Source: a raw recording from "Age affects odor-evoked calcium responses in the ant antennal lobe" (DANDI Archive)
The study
The authors image odour-evoked calcium in the antennal lobe of living clonal raider ants (Ooceraea biroi), comparing two-week-old, nurse-like with two-month-old, forager-like workers. Ants received five general odorants or two alarm pheromones, at 3% or 48% in paraffin oil, or the solvent.

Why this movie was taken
It is one trial of that collection, not chosen for what it shows: a 15-day-old line B worker given 3% 4-methyl-3-heptanone, an alarm pheromone, triggered from 2.4 to 7.4 s. GCaMP6s, in Orco-positive olfactory sensory neurons, reports calcium in their axons in the glomeruli. Right lobe; up is lateral, right anterior, though the picture may be rotated or mirrored. Two-photon; 40 volumes, 1.21 s apart, 0 to 47.18 s; 0.385 µm per pixel. Top row: mean of 4 planes 25-70 µm deep; bottom: mean of 4 planes 85-130 µm deep. Left: fluorescence, contrast set per row. Right: dF/F against the first 3 volumes (dark grey none, brighter a rise, black a fall). Only 8 of 33 planes are used, so some glomeruli are missed. Planes are aligned in x and y only; depth shifts can cause flicker or mottling, and bleaching slow dimming.

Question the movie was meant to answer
Does fluorescence in the lobe change in relation to the odour and, if so, where, when and for how long?

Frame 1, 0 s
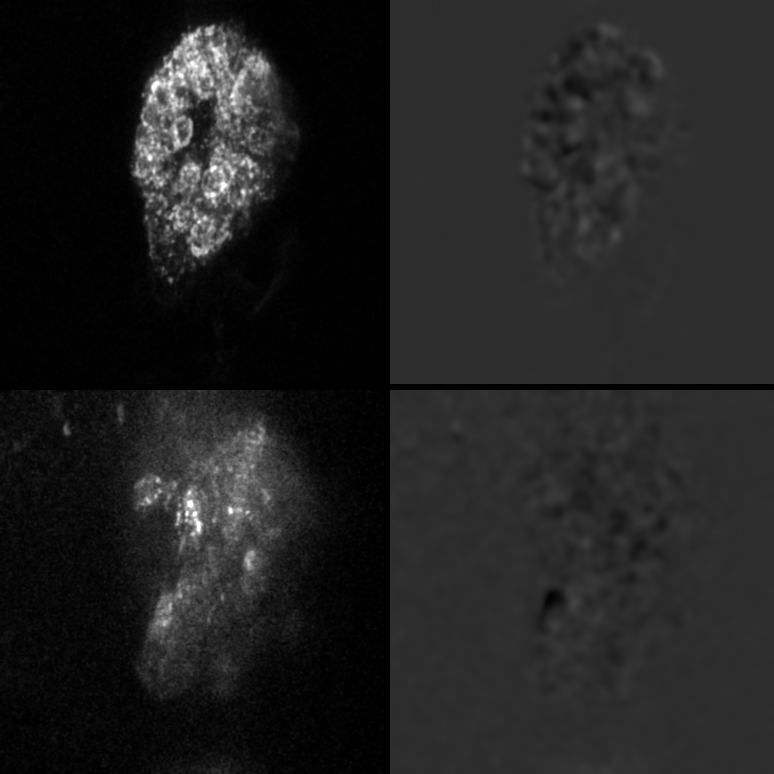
The axon terminals of Orco-positive olfactory sensory neurons fill this antennal lobe, and before the odour they show resting fluorescence with no organised response. These neurons have their cell bodies in the antenna. In insects generally, axons sharing a receptor type converge on one or a few glomeruli, where they drive projection neurons and local interneurons; the clonal raider ant has roughly 500 glomeruli. Odour binding opens receptor-Orco channels, spikes travel to the terminals, and calcium entering there brightens GCaMP6s. The trial asks which glomeruli, if any, a low dose of 4-methyl-3-heptanone recruits, and for how long.

In the shallow planes, speckled terminals pack rounded glomeruli around a dark core, probably neuropil or tracts lacking labelled axons. Deeper, signal is dimmer and patchier, partly because tissue scatters light, with a few brighter clusters. Resting brightness reflects terminal density and indicator expression as well as calcium, so bright glomeruli need not be active.

dF/F is mostly fine mottling around zero. One compact deep spot sits below its own baseline, which averages this volume and the next two, so it must be brighter in at least one of those. Spontaneous activity or a small depth shift could explain that, and the third volume falls at about odour onset.

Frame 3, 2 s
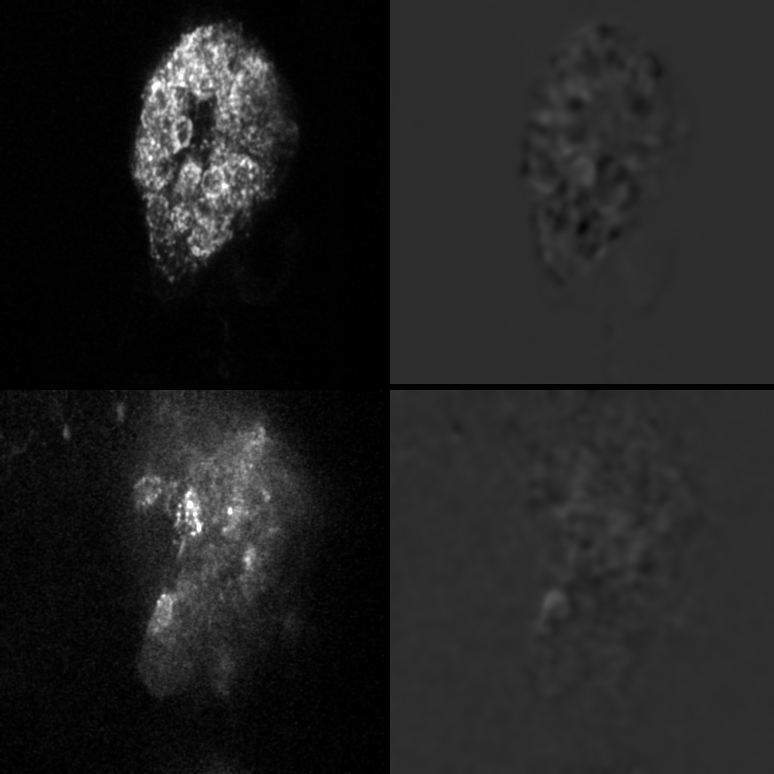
The sensory axon terminals still show no clear odour response; this volume falls at about the trigger, when odour may barely have reached the antenna. Two deep sites change steadily instead. The compact spot noted earlier goes from about 20% below baseline, through about zero, to nearly 20% above it, as a diffuse patch of terminals becomes a sharply outlined, rounded glomerulus. A cluster just anterior to the brightest deep cluster climbs more gently over the same volumes, from about 9% below to 8% above.

Calcium rises in single glomeruli could produce this, but a slow shift in depth is more likely. The changes began before the odour, the spot's outline changes as well as its brightness, and shallow glomeruli change texture too, with one bright lateral-anterior glomerulus losing its outline. The mottling also reverses in places without a coherent glomerular pattern.

Because these three volumes define the baseline, opposite deviations at its two ends are expected from steady drift. If either site reflects odour-evoked calcium, it would need to depart from this pre-odour slope during the odour and keep the rise.

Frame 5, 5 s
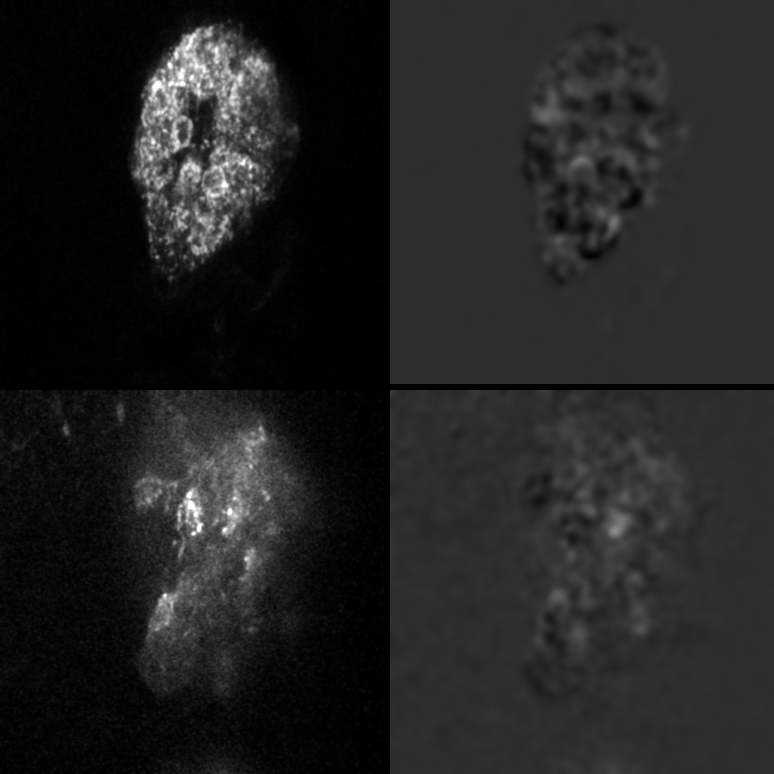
Two kinds of change now separate among the deep sensory terminals during the odour. Just anterior to the brightest deep cluster, a cluster brightens from about 16% at 3.6 s to almost 40% as a few bright points become a fuller patch, making it the strongest rise so far. However, it was already climbing by about 8% per volume before the trigger, so only the last step exceeds that slope.

Nearer the medial edge, a more posterior patch of terminals was flat through the baseline; it rises by about 5% in the first volume after the trigger and about 16% in the second. A more anterior medial patch joins it at 5 s. That timing fits odour arrival, receptor-driven spiking and calcium building up in the terminals, which the slow indicator GCaMP6s reports with some lag. If real, the response is sparse, limited to a very few glomeruli.

Tissue movement in depth remains a serious alternative, above all for the brighter cluster. Its neighbour becomes more ring-like, the rounded glomerulus at the lateral-posterior edge loses definition, and shallow glomeruli show stronger paired rises and falls along their borders. The earlier deep spot breaks into mixed rises and falls, which supports drift there. A rise that persists and then decays slowly, whatever the surrounding texture does, would favour calcium.

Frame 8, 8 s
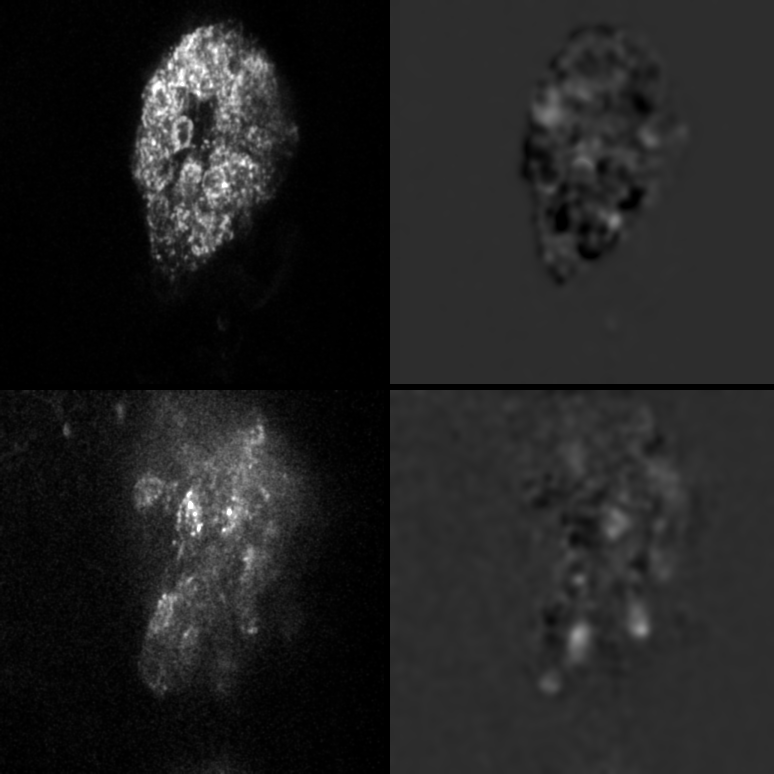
The posterior medial terminals give the most odour-like signal yet. Their patch climbs volume by volume, from about 16% at 5 s to 48% about 1 s after the odour ends, and from 6 s it is the strongest rise in the deep planes. A weaker patch at the medial-posterior edge joins at 6 s at about 15%. Sustained receptor drive that loads calcium into a few glomeruli, reported with GCaMP6s lag, would produce such a ramp. In the ant Camponotus, some glomeruli likewise peak only after the odour stops, though there the signal came from projection neurons (PMC2841603).

The candidate cluster beside the brightest deep cluster behaves differently: it eases from almost 40% to about 30% during the odour and then holds. Desensitisation or presynaptic inhibition could cause that, but so could movement. The anterior medial patch also rises, to about 40%.

Gradual depth drift is still active, since the shallow glomeruli's paired rises and falls deepen in fixed positions and the medial-posterior compartment gains a clearer outline. In the medial patches haze gives way to bright points, which either drift or calcium in individual terminals could cause. A slow decay that ignores further tissue movement would favour calcium; a plateau or abrupt swings would favour drift.

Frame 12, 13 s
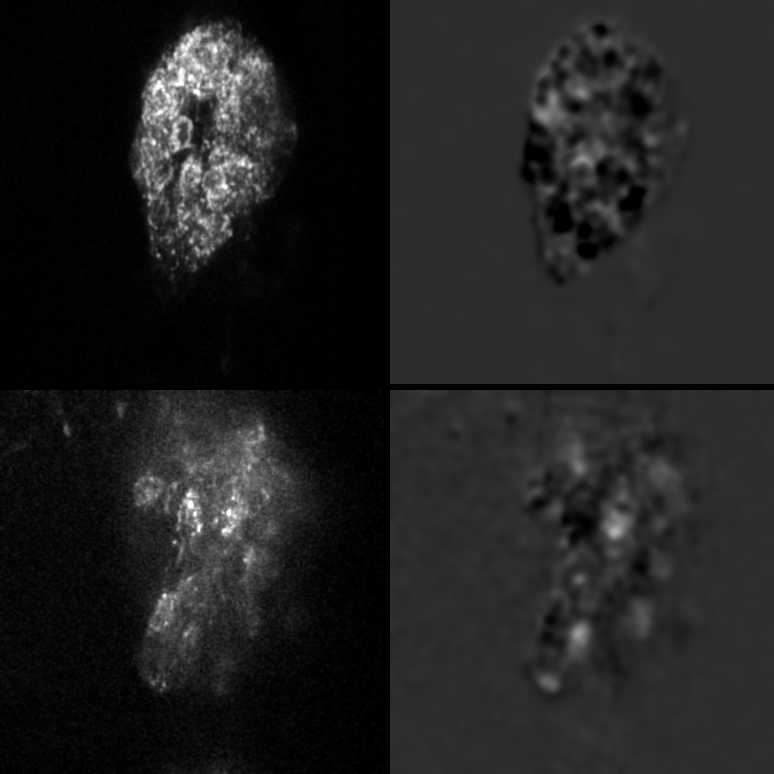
The deep sensory terminals stay bright almost 6 s after the odour ended, but for different probable reasons. The posterior medial patch peaks at about 55% near 10 s, a little over 2 s after odour offset, then holds just under 50%. The patch at the medial-posterior edge peaks at about 30% near 11 s. A rise that starts during the odour, crests soon after it and then stops growing is what slow calcium clearance reported by GCaMP6s would look like, although lasting local displacement could still contribute.

The candidate cluster beside the brightest deep cluster climbs again to about 50%, its strongest level so far, with no odour present, while the brightest cluster falls further below baseline. Desensitisation or inhibition now looks an unlikely reason for its earlier dip. The anterior medial patch fades by 10 s, returns at 12 s and fades again, a back-and-forth better explained by terminals shifting through the imaged planes than by slow GCaMP6s decay.

Shallow glomeruli ease slightly at 11 s, then show their deepest, most widespread falls in the same small spots, so tissue displacement explains the candidate and shallow changes most simply.

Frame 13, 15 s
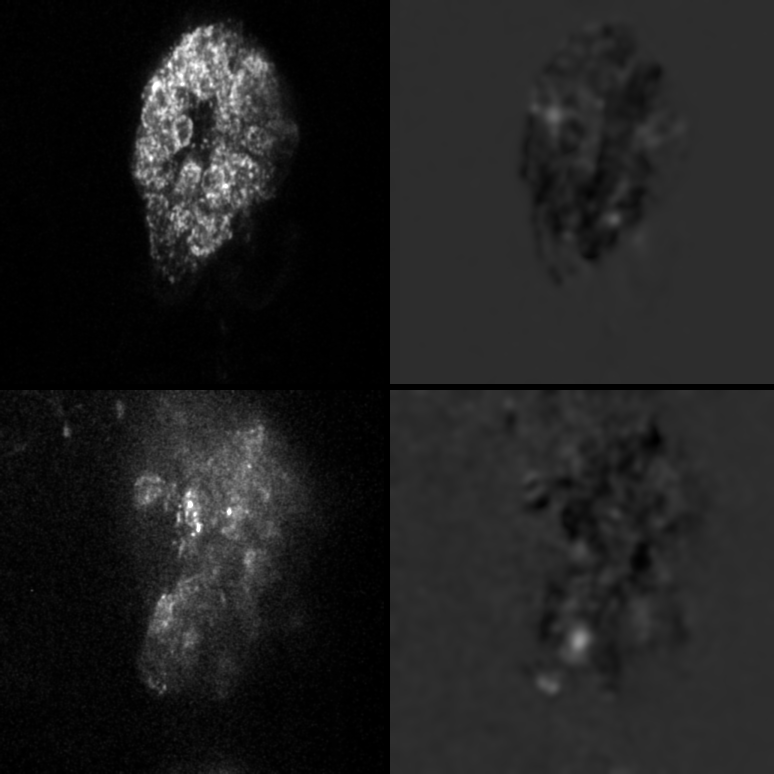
The sensory terminals lose most of the deep pattern in a single volume, about 7 s after the odour ended. The candidate cluster beside the brightest deep cluster drops from its strongest rise to baseline, its many bright terminals shrinking to one or two points. At the same moment the shallow glomeruli regain clear outlines, and their deep, spotty falls give way to mild, broad dimming. Calcium clearance from one glomerulus would not reorganise both depths together, and a collapse within 1.2 s is abrupt for GCaMP6s, so the tissue has probably shifted back close to its starting position. That further weakens this cluster as an odour response.

The posterior medial patch passes the test the candidate fails. With the tissue nearly back where it began, it still stands about 40% above baseline, and the medial-posterior edge patch remains raised at about half its peak, while the anterior medial one fades. Displacement should have removed most of the posterior rise if it had caused it, so lingering odour-evoked calcium is now the better explanation there. The return is not perfect in the deep planes, so some local displacement may remain.

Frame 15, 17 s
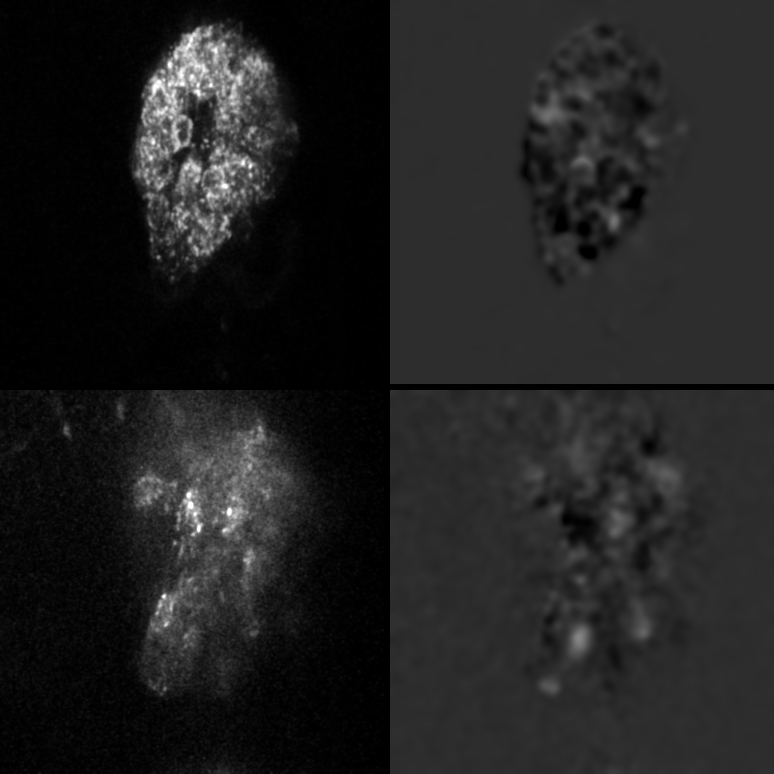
The sensory terminals move partway back to the state they left at 15 s, about 10 s after the odour ended, which points to brain movement rather than renewed odour drive. At 16 s the shallow glomeruli still show only mild, broad dimming and the candidate cluster beside the brightest deep cluster stays near baseline. One volume later the shallow glomeruli regain spotty falls in much the same places, and the candidate cluster brightens to about half its 13 s level as its bright points multiply. That repeated coupling across depths strengthens the case that this cluster moves in and out of the imaged planes, probably as the ant shifts or its muscles contract.

The medial patches do not follow that switch closely. The more posterior one stays at about 30 to 40% throughout and the medial-posterior edge patch stays weakly raised, as slowly clearing calcium would. The anterior one brightens at 16 s, when the shallow glomeruli are calm, then weakens; local deformation or spontaneous calcium could explain it.

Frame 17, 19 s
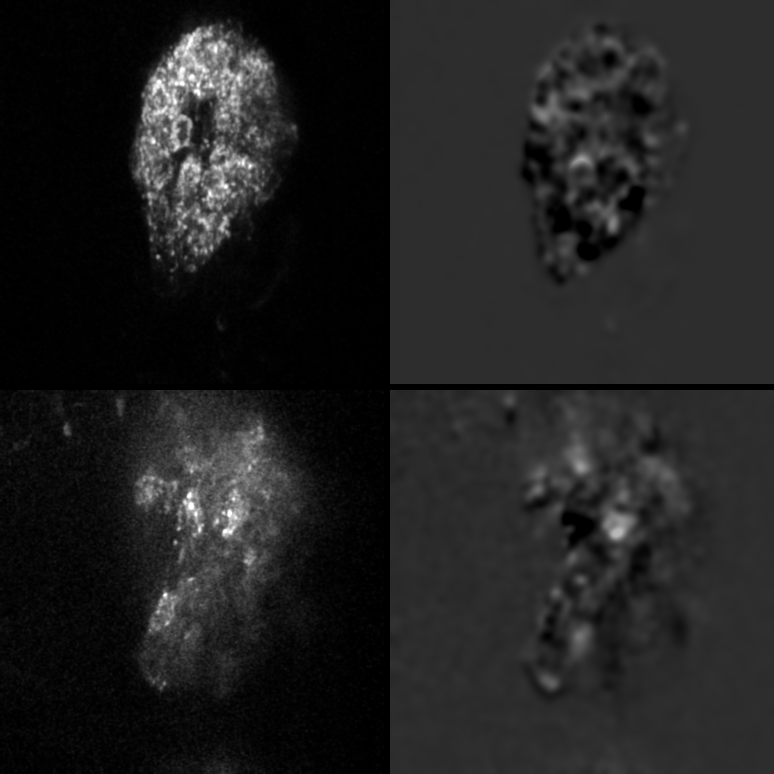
The lobe's sensory terminals shift again as tissue, about 12 s after the odour ended, and here the movement shows more directly. At 18 s the candidate cluster rises modestly; by 19 s it brightens sharply to over 50% as its terminals fill out, while the brightest cluster beside it falls further and the shallow glomeruli's spotty falls deepen and spread.

Also at 19 s, the deep rounded glomerulus at the lateral-posterior edge, the medial-posterior edge of the lobe and a small structure outside the lobe all become brighter on their lateral side and darker on their medial side. A shared displacement toward lateral, about 0.6 µm for the glomerulus, explains this; calcium confined to glomeruli would not. Some depth shift probably accompanies it.

The anterior medial patch persists at 18 s but disappears at 19 s, so it is sensitive to this movement. The more posterior one only eases, from about 33% to 28%, and remains compatible with slowly clearing calcium.

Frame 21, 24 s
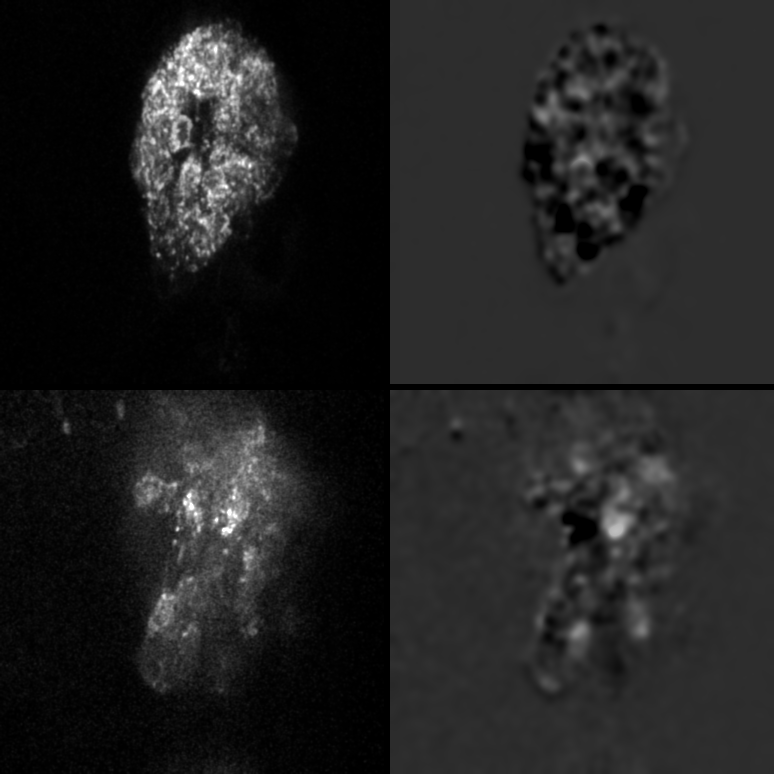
The lobe's sensory terminals remain displaced 14 to 17 s after the odour ended, with the tissue now apparently alternating between two positions. The anterior medial patch returns at 21 s, nearly disappears at 22 s, stays weak at 23 s and returns at 24 s. When it is bright, a string of points sharpens in the fluorescence between it and the candidate cluster, and the bright-dark pairing on the small structure outside the lobe tends to weaken. This ties the patch to movement: terminals probably enter and leave the imaged planes, since GCaMP6s decays too slowly to switch off within one volume.

The candidate cluster behaves differently, staying strongly raised throughout and peaking near 80% around 23 s, while the brightest cluster beside it stays deeply below baseline. Sustained calcium in its terminals cannot be excluded, but this opposite pairing, and the unchanged spotty falls in shallow glomeruli, fit a lasting displacement better. None of these swings is locked to the odour.

The posterior medial patch holds through them at about 35%, and the medial-posterior edge patch fades by 24 s, so both are more steady than the tissue around them.

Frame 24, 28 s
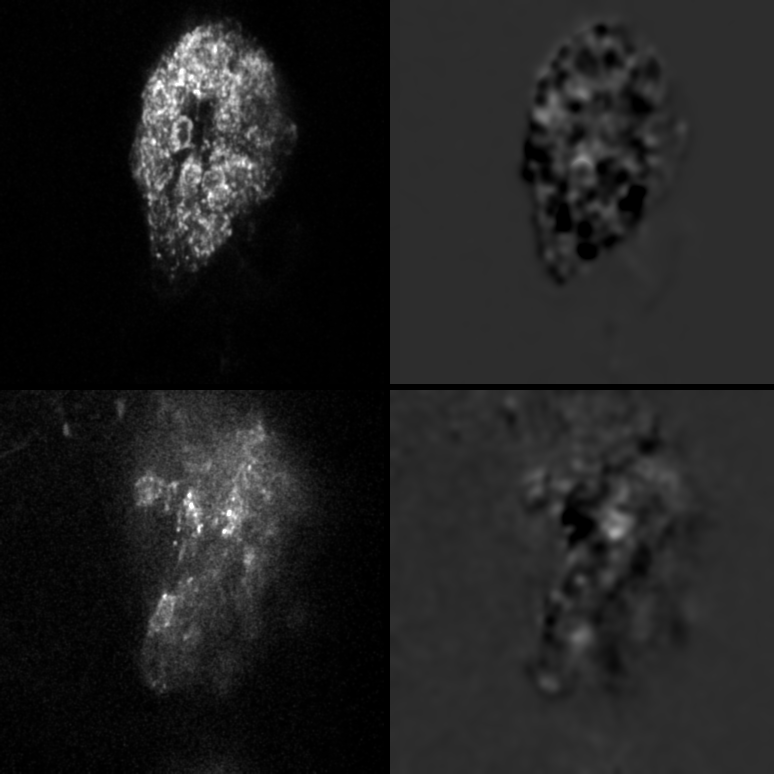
The lobe's sensory terminals keep switching between two tissue positions, 17 to 20 s after the odour ended, with no renewed odour response. The anterior medial patch vanishes at 25 s, returns at 27 s and vanishes again at 28 s. Each time it goes, the string of points beside it blurs and the terminals just lateral to it fall below baseline. GCaMP6s would not normally clear so completely within one volume, so the patch probably moves in and out of the imaged planes. By 28 s a thin process outside the lobe has also come into view, which fits a depth change.

The candidate cluster stays raised but is weaker at 28 s, as is a diffuse rise in the lateral-anterior deep lobe. The brightest cluster remains far below baseline, and the shallow falls keep their places, easing slightly at 27 s. The posterior medial patch holds at 26 to 29% through both switches, about half its earlier peak. That steadiness suits odour-evoked calcium still clearing from its terminals, though lasting local displacement is not excluded.

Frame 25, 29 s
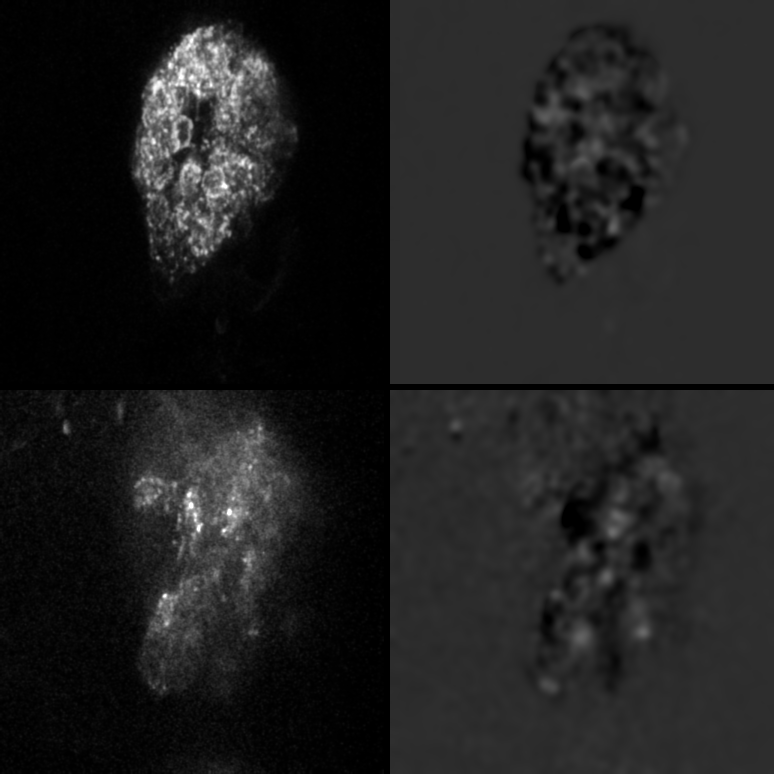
The lobe's sensory terminals shift as tissue again, about 22 s after the odour ended, with no sign of renewed odour drive. Shallow glomeruli regain rounded outlines while their spotty falls shrink and soften, and faint structures appear just outside the lobe. In the same volume the deep candidate cluster weakens further and the paired rises and falls on the lateral-posterior glomerulus fade. This resembles the partial return toward the earlier depth at 15 s, but the brightest cluster remains far below baseline, so recovery is incomplete.

The anterior medial patch returns within this one volume, and a small spot brightens between the candidate cluster and the medial patches. Yet a compact area lateral to the anterior patch darkens further, where I had linked such falls to the patch's disappearance. Two-position switching is therefore too simple; the lobe probably deforms unevenly. The posterior medial patch persists at about 20%, so calcium may still be clearing there, slowly.

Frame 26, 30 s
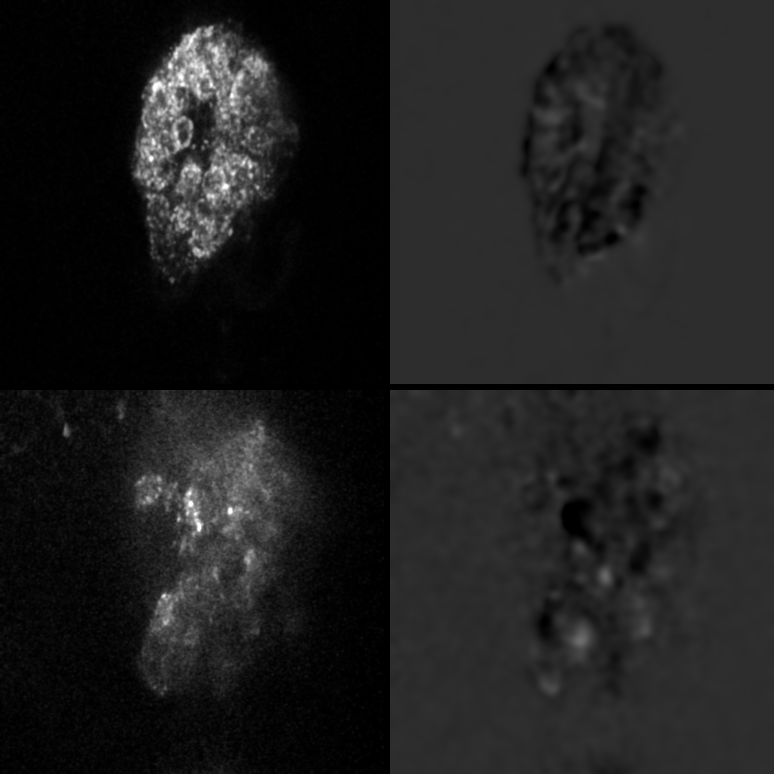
The lobe's sensory terminals complete the shift that began at 29 s, about 23 s after the odour ended, and the candidate cluster loses its apparent response for a second time. Its rise drops to slightly below baseline as its terminals reduce to one bright point, while the shallow glomeruli's deep, spotty falls thin into mild, fine dimming. This repeats the 15 s collapse across both depths, so tissue returning toward its earlier position explains it better than calcium clearing from one glomerulus. The lateral-anterior rise fades too, but the brightest cluster stays far below baseline, so the return is still uneven.

The posterior medial patch, still about 24% above baseline, and the small spot beyond the candidate cluster stay bright, while the anterior medial patch weakens. The posterior patch has now survived both returns of the shallow lobe to nearly its starting state, after rising during the odour and declining slowly since, which makes it the strongest case for odour-evoked calcium in this trial. Some lasting local displacement could add to it.

